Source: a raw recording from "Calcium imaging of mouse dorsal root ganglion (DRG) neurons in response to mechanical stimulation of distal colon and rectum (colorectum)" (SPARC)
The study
The authors record calcium signals in DRG neurons while stimulating the attached mouse colorectum mechanically (distension, mucosal shear) or chemically, to characterise colorectal afferents and map them across thoracolumbar and lumbosacral ganglia.

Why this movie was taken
It is one of many recordings across ganglia, mice and stimuli. It shows the L5 DRG of mouse 20200901 (saline group), ex vivo and still connected to the colorectum. VGLUT2 sensory neurons express GCaMP6f (brighter when calcium rises); few serve the colon. The file name gives graded distension (15 to 60 mmHg steps); onset times are not recorded. "Lyr1" is probably a focal layer. Left: widefield fluorescence, reduced in size. Right: the same field aligned, showing each spot's rise over baseline relative to its surroundings (black none, white 5%), lightly smoothed in space and time. It hides field-wide changes; focus shifts, movement or debris can light it up, and rings or crescents are probably dust. One frame in 7 of 1225 was kept (175), so brief events can be missed. No time stamps (complete recordings in the series last about 30 to 35 s); scale unknown.

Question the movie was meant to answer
Do any neurons in this ganglion change calcium during colorectal distension, and if so where and when?

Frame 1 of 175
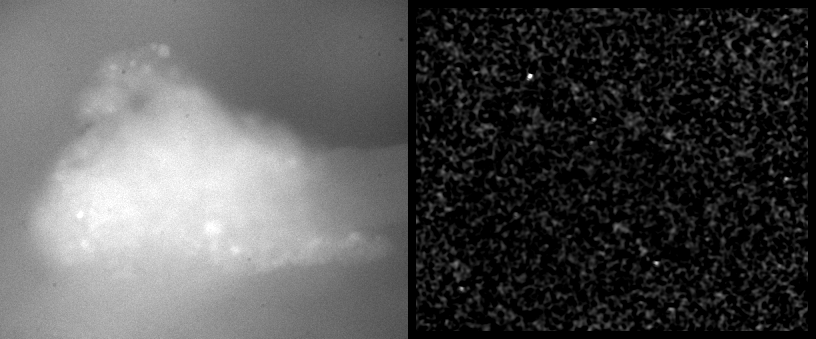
The L5 dorsal root ganglion holds the cell bodies of sensory neurons, each sending one axon branch to the periphery and another toward the spinal cord. A few of these neurons innervate the colorectum. From other work, distending the gut wall opens mechanically gated channels in such endings; the spikes travel to the ganglion, invade the soma and open voltage-gated calcium channels, so GCaMP6f brightens within a fraction of a second and fades more slowly as calcium is cleared. Graded pressure should therefore separate low-threshold from high-threshold afferents, although most L5 neurons serve the hindlimb and should stay silent.

At the start the ganglion appears to be at rest. Its packed somata merge into a diffuse glow, with single rounded cells resolved mainly at the tip, along the lower margin and on the tapering extension, probably a root or nerve. The few brightest somata may express more GCaMP6f, hold more resting calcium or simply lie in focus; brightness alone does not mean firing. The rise-over-baseline map shows only speckle spread equally over tissue and bath, plus a few pinpoints and a faint patch or two, none clearly a responding soma. No response can yet be claimed, and whether distension has begun is unknown.

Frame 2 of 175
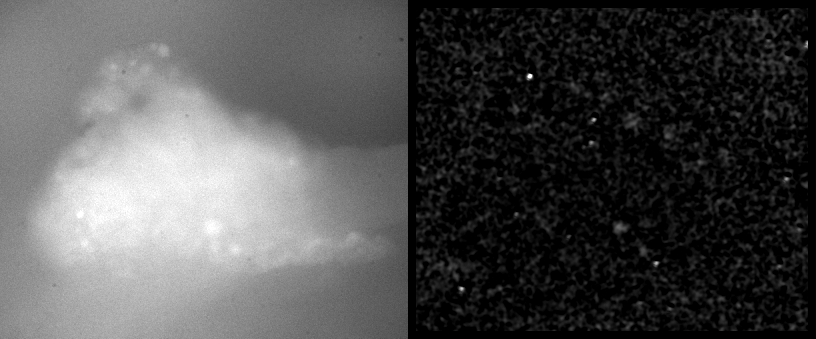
The ganglion's neurons still appear to be at rest: no soma brightens clearly between these frames, and the bright cells at the tip and lower margin keep their places and approximate brightness. The rise-over-baseline speckle is slightly weaker, over tissue and bath alike, so it is noise rather than neuronal calcium.

One faint patch deserves following. It coincides with the brightest soma on the lower margin and was already present in the first frame, so it shows no onset here. That neuron may hold slightly raised calcium, perhaps from ongoing firing, but a small focus or position change in such a bright cell would look the same. Fainter patches near the upper edge sloping toward the nerve are equally uncertain. The pinpoints stay put, are much smaller than somata and in places lie beside dust specks, so they are probably not cells. A distension response would need a soma-sized rise that clearly grows and then decays.

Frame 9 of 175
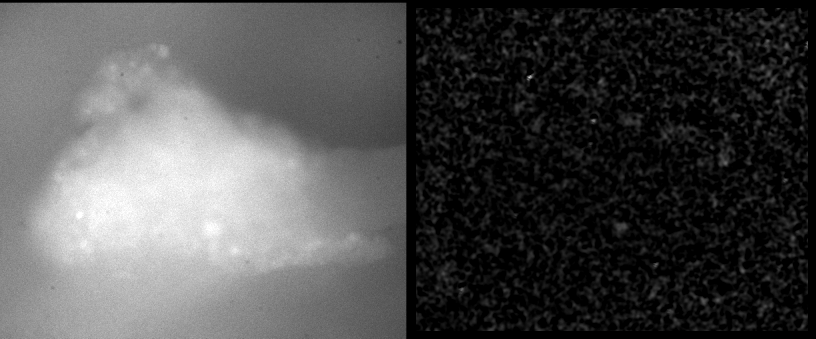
The ganglion is pulled out of its resting position at the end of this interval, probably because the first pressure step has begun in the gut. Until the last frame the tissue is motionless; then, within a single kept frame, the somata and the dust specks part by about a fifth of a soma's width, mostly across the nerve with a smaller component toward it. The same shift begins at this same point in two other focal layers of this ganglion and in an S1 ganglion recorded under graded distension, and is absent from a mucosal shear recording, so bath flow or chance handling explains it poorly. Pressure itself is not recorded, so this remains an inference.

No neuron answers yet. The bright soma on the lower margin keeps its faint patch, which weakens slightly instead of building, and patches along the upper edge toward the nerve only wax and wane. Most pinpoints dim as the tissue shifts, as dust would.

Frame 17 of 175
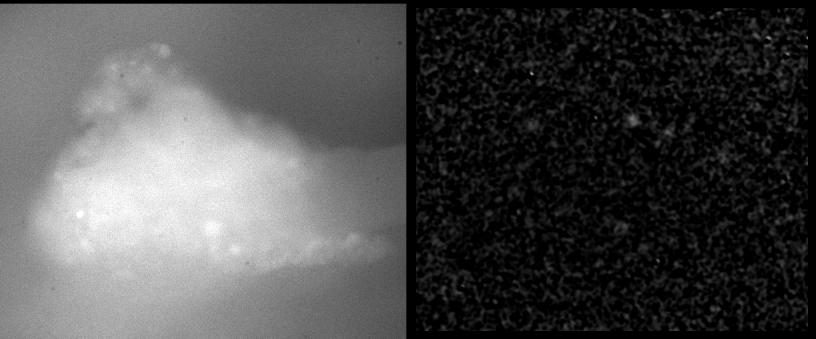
The ganglion is held in its displaced position, so the gut is probably distended at the lowest pressure, and no neuron shows a clear recruitment. Low-threshold afferents should fire from this step onward; in an S1 ganglion filmed under the same protocol, one such soma brightens within a second or so of the shift.

The nearest thing here lies just inside the upper margin on the slope toward the nerve. The faint smear noted there earlier condenses into a compact, roughly soma-sized spot in the second half of the interval. The gain is only a few tenths of a percent over a patch that has been there since the first frame, so it is not a new onset. It also lies by a steep brightness edge with no distinct soma, weaker patches flicker farther along that edge, and dust in the bath lights up again at the same time. A deep cell firing slowly could look like this, but a small focus change explains it more simply. The bright lower-margin neuron has faded further.

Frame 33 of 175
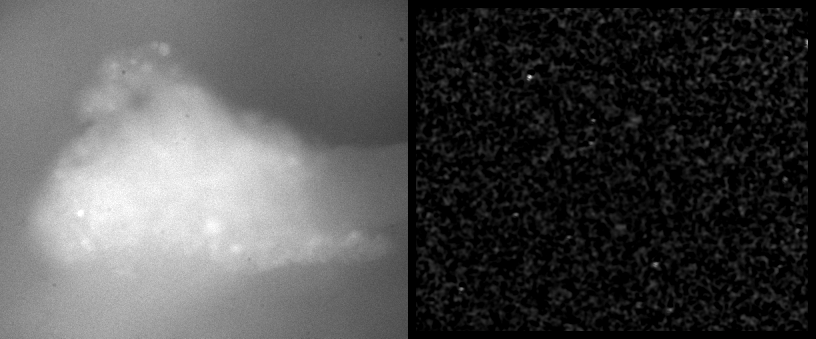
The ganglion returns to its resting position at the very end of this interval, probably as the first pressure step is released; the displacement has lasted some four to five seconds, if the recording has the usual length, which matches the 5 s steps described for this preparation (PMC6513768). No neuron followed that hold with a rise and a fall.

The candidate near the upper margin slips back to about its opening level during the hold, dipping and partly recovering, while a weaker patch farther along the same edge also declines. It remains above the speckle when the tissue snaps back, and nothing collapses there. A stretch-sensitive afferent should instead lose calcium after release. The patch therefore looks like a slow focus or tissue effect, although a deep neuron with steady activity unrelated to the gut cannot be excluded. The bright lower-margin neuron keeps a faint, fluctuating patch with no sustained rise. The strongest remaining pinpoints are too small to be cell bodies.

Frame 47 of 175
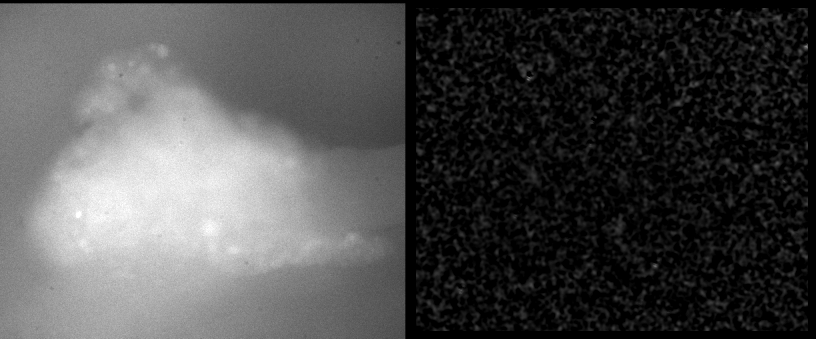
The ganglion rests at its starting position for about a second and a half and is then displaced again, probably by the second pressure step. By the end it has moved about as far as in the first hold and in the same direction. No soma answers with a clear calcium rise.

The second shift is informative about the weak patches. The candidate near the upper margin peaks just before the shift and loses about half its signal within roughly a second of it, the weaker patch farther along that edge fades out, and a new faint patch begins to appear within the main body below the tip. Neurons excited by distension would brighten together at this moment; patches lost in one place and gained in another fit a ganglion that tilts or changes focus as it is pulled. The sub-cellular pinpoints brighten while the tissue is back at its starting position and fade as it leaves, as dust would. The bright lower-margin neuron also peaks before the shift, so it is not recruited by it.

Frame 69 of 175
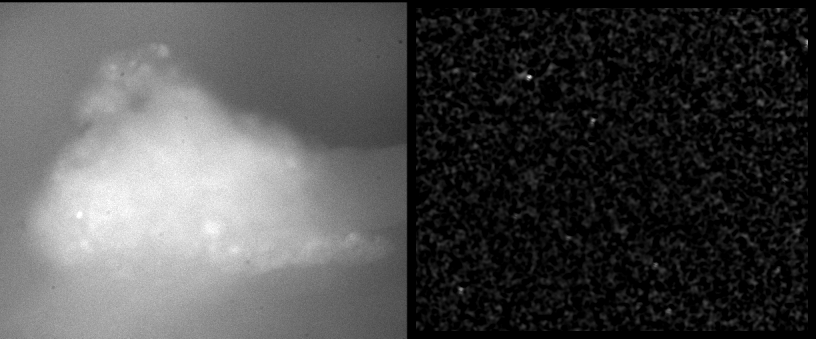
The ganglion stays displaced for most of this interval and then slips partly back, probably the second pressure step and its release. The hold lasts some four to five seconds, like the first, and creeps to a slightly larger displacement, as expected if a higher pressure pulls harder on viscoelastic tissue. No neuron rises and falls with it.

The faint, diffuse patch in the main body below the tip gains just under 1% over about two seconds, peaks early in this interval while the tissue is held, and has lost about half by the end. It is soma-sized and could be a deep neuron that fires at the onset and adapts. However, it appeared as patches along the upper margin were lost, so a change of tilt or focus is as likely.

Sharp pinpoints persist through the hold, vanish almost at once as the tissue slips back, then partly return. Several lie in the bath beyond the nerve, so they are dust. The upper-margin candidate and the bright lower-margin neuron show no sustained rise.

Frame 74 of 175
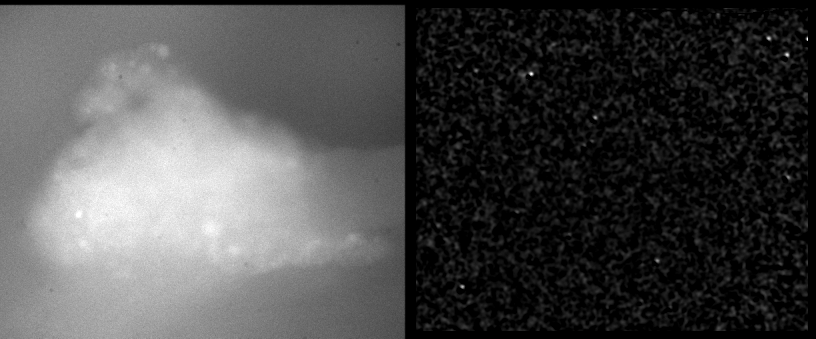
The ganglion first relaxes back to its starting position and is then pulled out again farther than before, probably the end of one pause and the start of the third pressure step. The whole swing takes about a second, if the recording has the usual length. The tissue moves mostly across the visible nerve, with a smaller component toward it, as in the earlier shifts; traction from the distending gut could act in this direction, since the nerve's course outside the field is unknown.

No neuron responds within this first moment of the pull. The sub-cellular pinpoints fade almost together, then reappear slightly displaced in the same direction, and new ones emerge in the bath, some beside dark specks; dust explains this sequence. A very weak, diffuse brightening may be starting at the upper edge of the tip, but it cannot be separated there from the movement of a steep edge. The upper-margin candidate, the bright lower-margin neuron and the patch in the main body show no rise.

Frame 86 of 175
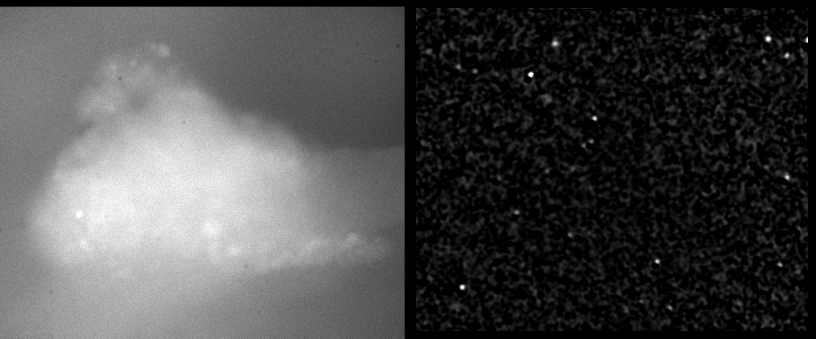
The ganglion is now held farther from rest than in either earlier hold, probably under the third pressure step, and one small spot at the upper edge of its tip starts to brighten. The spot becomes distinct about a second into the hold and climbs gradually, to roughly 5% above its surroundings by the end. A high-threshold afferent, the only class reported from L5 in earlier work (PMC6513768), could be recruited at this pressure, and rapid firing could fuse into a smooth rise. But the spot is only about a third as wide as the round somata beside it, and so slow a climb does not mark the moment of the pull.

A second, diffuse, soma-sized patch appears faintly in the dark hollow between the tip and the main body. The hollow could simply let in more stray light as the tissue tilts. The sub-cellular pinpoints brighten together over tissue and bath and then hold, as displaced dust would. The upper-margin candidate and the bright lower-margin neuron remain within the speckle.

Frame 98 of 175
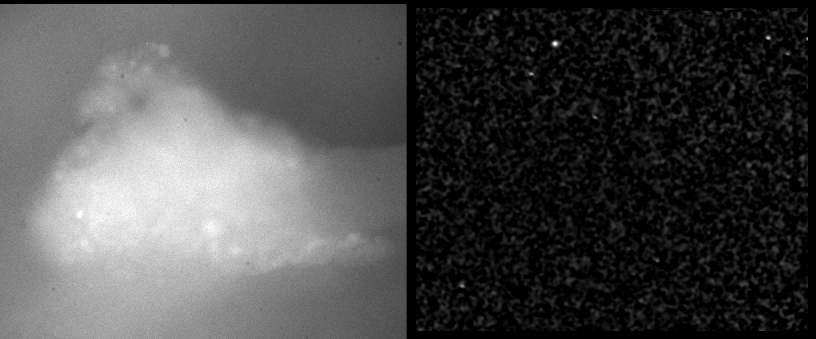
The ganglion is held displaced for most of this interval and swings about halfway back at the end, probably as the third pressure step is released after four to five seconds. The spot at the upper edge of the tip behaves differently from everything around it: it keeps climbing, by about a quarter, and stays bright as the tissue returns, while nearly all sub-cellular pinpoints collapse together over tissue and bath alike.

Surviving the return separates the spot from dust on the optics. A soma that had been firing would also keep its calcium for a second or more after release. However, the spot remains far narrower than the neighbouring somata, and a bright fragment or process stuck to the ganglion's surface, coming gradually into focus, would behave the same way. A distension response is possible, not shown.

The patch in the hollow weakens during the hold and is lost at the release. The upper-margin candidate and the bright lower-margin neuron show no sustained rise.

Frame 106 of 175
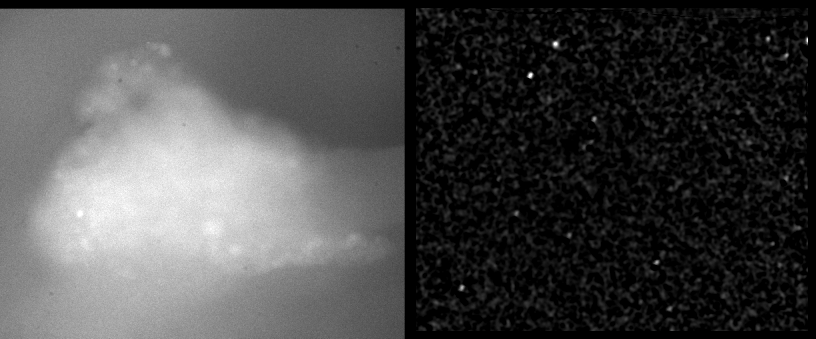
The ganglion stays in its partly returned position for about a second and a half and is then pulled out abruptly, in one kept frame, to its largest displacement so far, probably the start of the fourth and highest pressure step. The spot at the tip's upper edge shines through both states almost unchanged.

The spot keeps its place among the tip's somata while the tissue jumps by almost half a soma's width relative to the dust. It is therefore part of the ganglion or stuck to it. Its meaning is less clear. A neuron driven by distension should dim during the pause and brighten at a stronger pull; this one does neither within the interval, though calcium can outlast a pause this short and the map is at its upper limit here. A fragment or process held in focus would simply persist. Dust lights up again at the jump, including a sharp pinpoint beside a dark speck within the tip. No other soma is recruited.

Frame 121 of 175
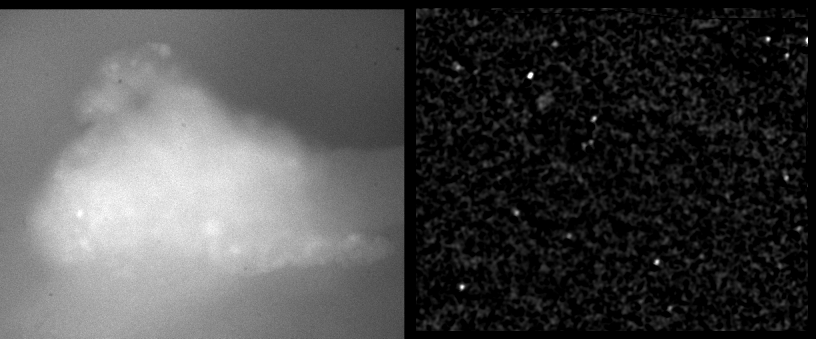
The ganglion is held at its largest displacement so far, probably under the highest pressure, just when a colorectal afferent should fire hardest; instead the spot at the tip's upper edge fades. It keeps its plateau for about a second into the hold and then falls over roughly two seconds to just above the speckle, while the tissue remains displaced. An afferent that adapts or fails under strong stretch could do this, but a high-threshold neuron would not normally give its strongest signal between two pulls and lose it during the larger one. A surface fragment leaving focus, as this larger pull tilts the tip, fits better.

The soma-sized patch in the dark hollow between the tip and the main body reappears with the displacement and grows to about 1%. It was there more faintly in the previous hold and absent in the pause between. That follows the tissue's position closely, so stray light entering the hollow is likelier than a deep neuron, although a weak neuron driven by pressure would share this timing. No other soma is recruited.

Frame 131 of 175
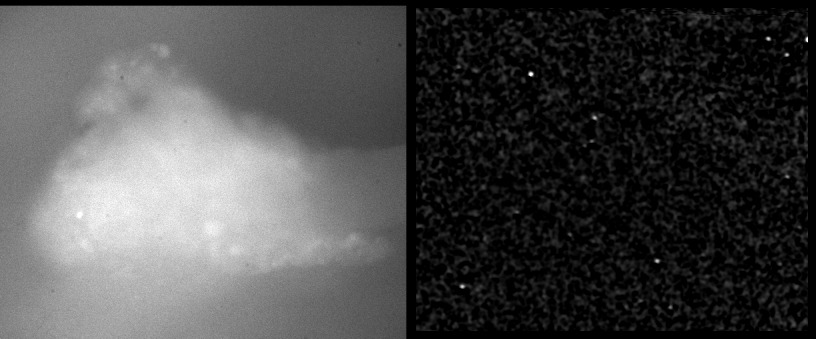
The ganglion is held displaced for most of this interval and begins to swing back at its end, probably as the highest pressure step is released after another four to five seconds. No soma has risen with this hold, the strongest test of the series.

The patch in the hollow between the tip and the main body grows slightly, reaching just over 1%, until the tissue starts to move and then falls within the few tenths of a second of that swing. A soma would still be clearing calcium after its firing stopped, so this patch follows the tissue's position rather than a neuron's chemistry, although so weak a signal leaves room for doubt. The dust pinpoints dim along with it.

The spot at the tip's upper edge loses most of its remaining signal before the release and does not recover. Faint haze along the upper margin toward the nerve only flickers. The bright lower-margin neuron stays dim on the map throughout.

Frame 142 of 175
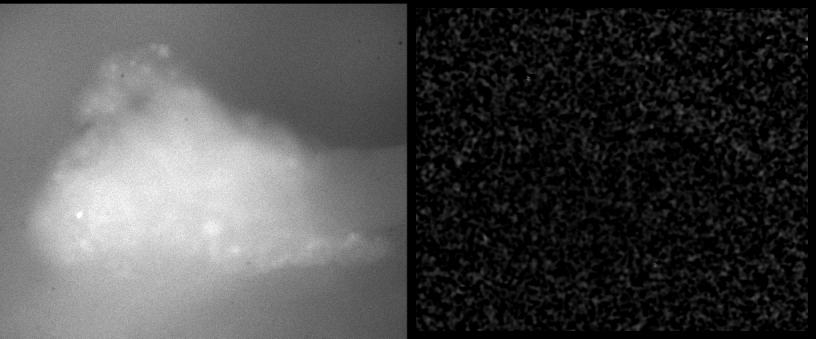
The ganglion settles toward rest over about a second and stays there, probably because the gut has been released from its last distension. It stops about a quarter of a soma's width short of where it began, as stretched tissue that creeps might. The remaining dust pinpoints fade together over tissue and bath, and the hollow patch finishes fading with them, which strengthens its link to movement.

The neurons stay silent at this sensitivity. With little movement to light up edges or dust, this is a clear view of the somata, and none rises above the speckle, including the tip candidate and the bright lower-margin cell. If pressure is back at baseline, silence is what most afferents should show, so it says little about their sensitivity. It does exclude a strong after-response in this layer: in two other focal layers of the same ganglion, recorded separately, a few somata brighten by 3 to 6% around the end of the last hold and fade over several seconds.

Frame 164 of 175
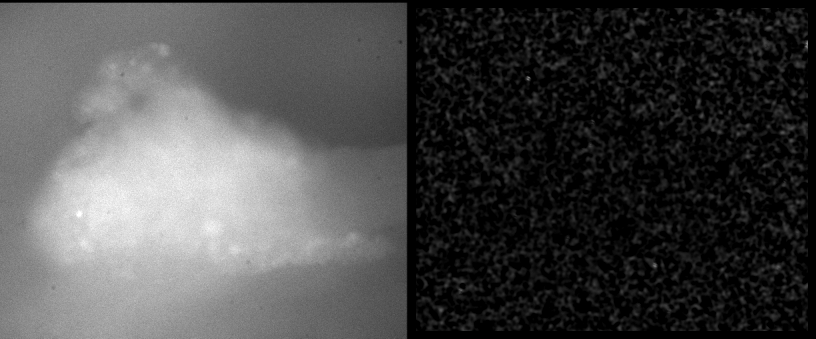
The ganglion lies almost still and its neurons remain silent at this sensitivity. Over roughly four seconds, if the recording has the usual length, no soma rises above the speckle, including the bright lower-margin cell, the tip candidate and the hollow. The two faint pinpoints that still show, one in the tip and one near the start of the lower extension, are sub-cellular and sit at dust specks that lit up during the earlier shifts.

The stillness suggests that pressure is off, so this stretch cannot test stretch sensitivity. The absence of responses during the four displaced holds is more telling. In other work pelvic muscular afferents of the mouse adapt slowly to maintained distension (PMC6288476), so one in focus should have built up visible calcium in holds of this length. Finding none is unsurprising in L5: of 791 colorectal afferents mapped in this kind of preparation, 90.8% lay in L6, 8.3% in S1 and only 0.9% in L5 (PMC6513768).

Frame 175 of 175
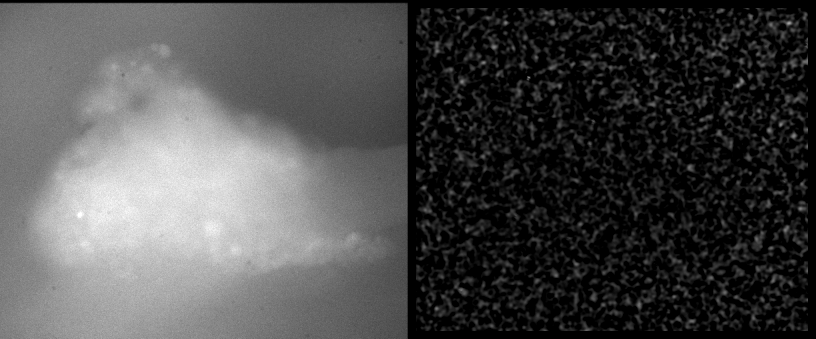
The ganglion's neurons finish the recording with no detectable calcium response, and the tissue, probably relieved of pressure, stays nearly still. The bright lower-margin soma keeps its brightness over these last two seconds or so, and faint haze along the upper margin only flickers. The last frame's stronger speckle covers bath and ganglion alike; it resembles the first frame's and probably reflects less smoothing at the recording's ends, not firing.

Across the movie the ganglion was displaced four times, each time farther, as a rising series of pressure steps would do, and no soma brightened and recovered in step. The spot at the tip's upper edge comes closest, but it is too narrow for a neighbouring soma, climbs slowly, peaks across a pause and fades during the largest displacement. Deep cells, single spikes falling between the kept frames, adapted afferents or axons that no longer conduct could all be missed. This focal layer offers no clear colorectal afferent.

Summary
The L5 ganglion houses sensory neuron somata whose peripheral axons mainly serve the hindlimb, with few reaching the colorectum: 0.9% of 791 colorectal afferents mapped in this kind of preparation lay in L5, all of them high-threshold (PMC6513768). In other work, gut stretch opens mechanically gated channels in such endings; the spikes invade the soma, calcium enters and GCaMP6f brightens.

Here the neurons of this layer stayed essentially silent while the ganglion itself was pulled four times, each time farther: frames 9 to 32, 41 to 64, 73 to 97 and 106 to 129, from about a third to three quarters of a soma's width. Each hold lasts some 4 to 5 s, assuming a 30 to 35 s recording. Two other focal layers of this ganglion and an S1 ganglion of another mouse show the same steps at nearly the same frames, and a mucosal shear recording shows none, so the shifts almost certainly follow the four pressure steps. Weak patches near the upper margin (from frame 1, lost after about frame 40), in the main body (frames 41 to about 85) and in the hollow beside the tip (third and fourth holds) rose by about 1% and are best explained by tilt or focus. The general glow fell by 6 to 10% over tissue and bath alike, so the dimming of the bright lower-margin soma is not evidence of falling calcium.

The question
The movie answers mostly no for this layer. The displacements supply the missing timing, and no soma brightens at a hold and recovers after it. Somata that do so are plain in the S1 recording, and rises of 3 to 6% are detected by the same measure in other layers of this ganglion. The closest candidate is a spot at the upper edge of the tip. It grows from about frame 75, is brightest from about 92 to 110, falls by 121 and is gone by about 133. It stays fixed to the tissue, but is about a third of a soma's width, peaks across the pause between the third and fourth holds and fades during the largest one. I would not count it as a colorectal afferent. Deep, weak or very brief responses could be missed.

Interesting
1. The tip spot rides with the tissue, so it is not dust on the optics. It could be a small neuron or process firing independently of the gut, or a fluorescent fragment passing through focus. Low confidence that it is a neuron. Film the same distension at finely spaced depths and repeat after blocking spikes with tetrodotoxin.

2. The ganglion's displacement seems to report gut pressure, with creep during each hold and incomplete return. Traction through the nerve is the likely route; pressure moving the surrounding tissue or bath is another. High confidence in the timing, low in the route. Spontaneous contractions are unlikely if, as in the published preparation, the bath contained nifedipine (PMC6513768). Record pressure with the images, and repeat with the nerve slackened.

3. In the two other focal layers of this ganglion a few somata brighten from late in the fourth hold or just after it and fade over several seconds; none does here. They could be high-threshold afferents with after-discharge, neurons excited by the pull on their own nerve, or spontaneous activity. Low confidence. Repeat the highest step alone several times, and compare with pulling the nerve without distending the gut.

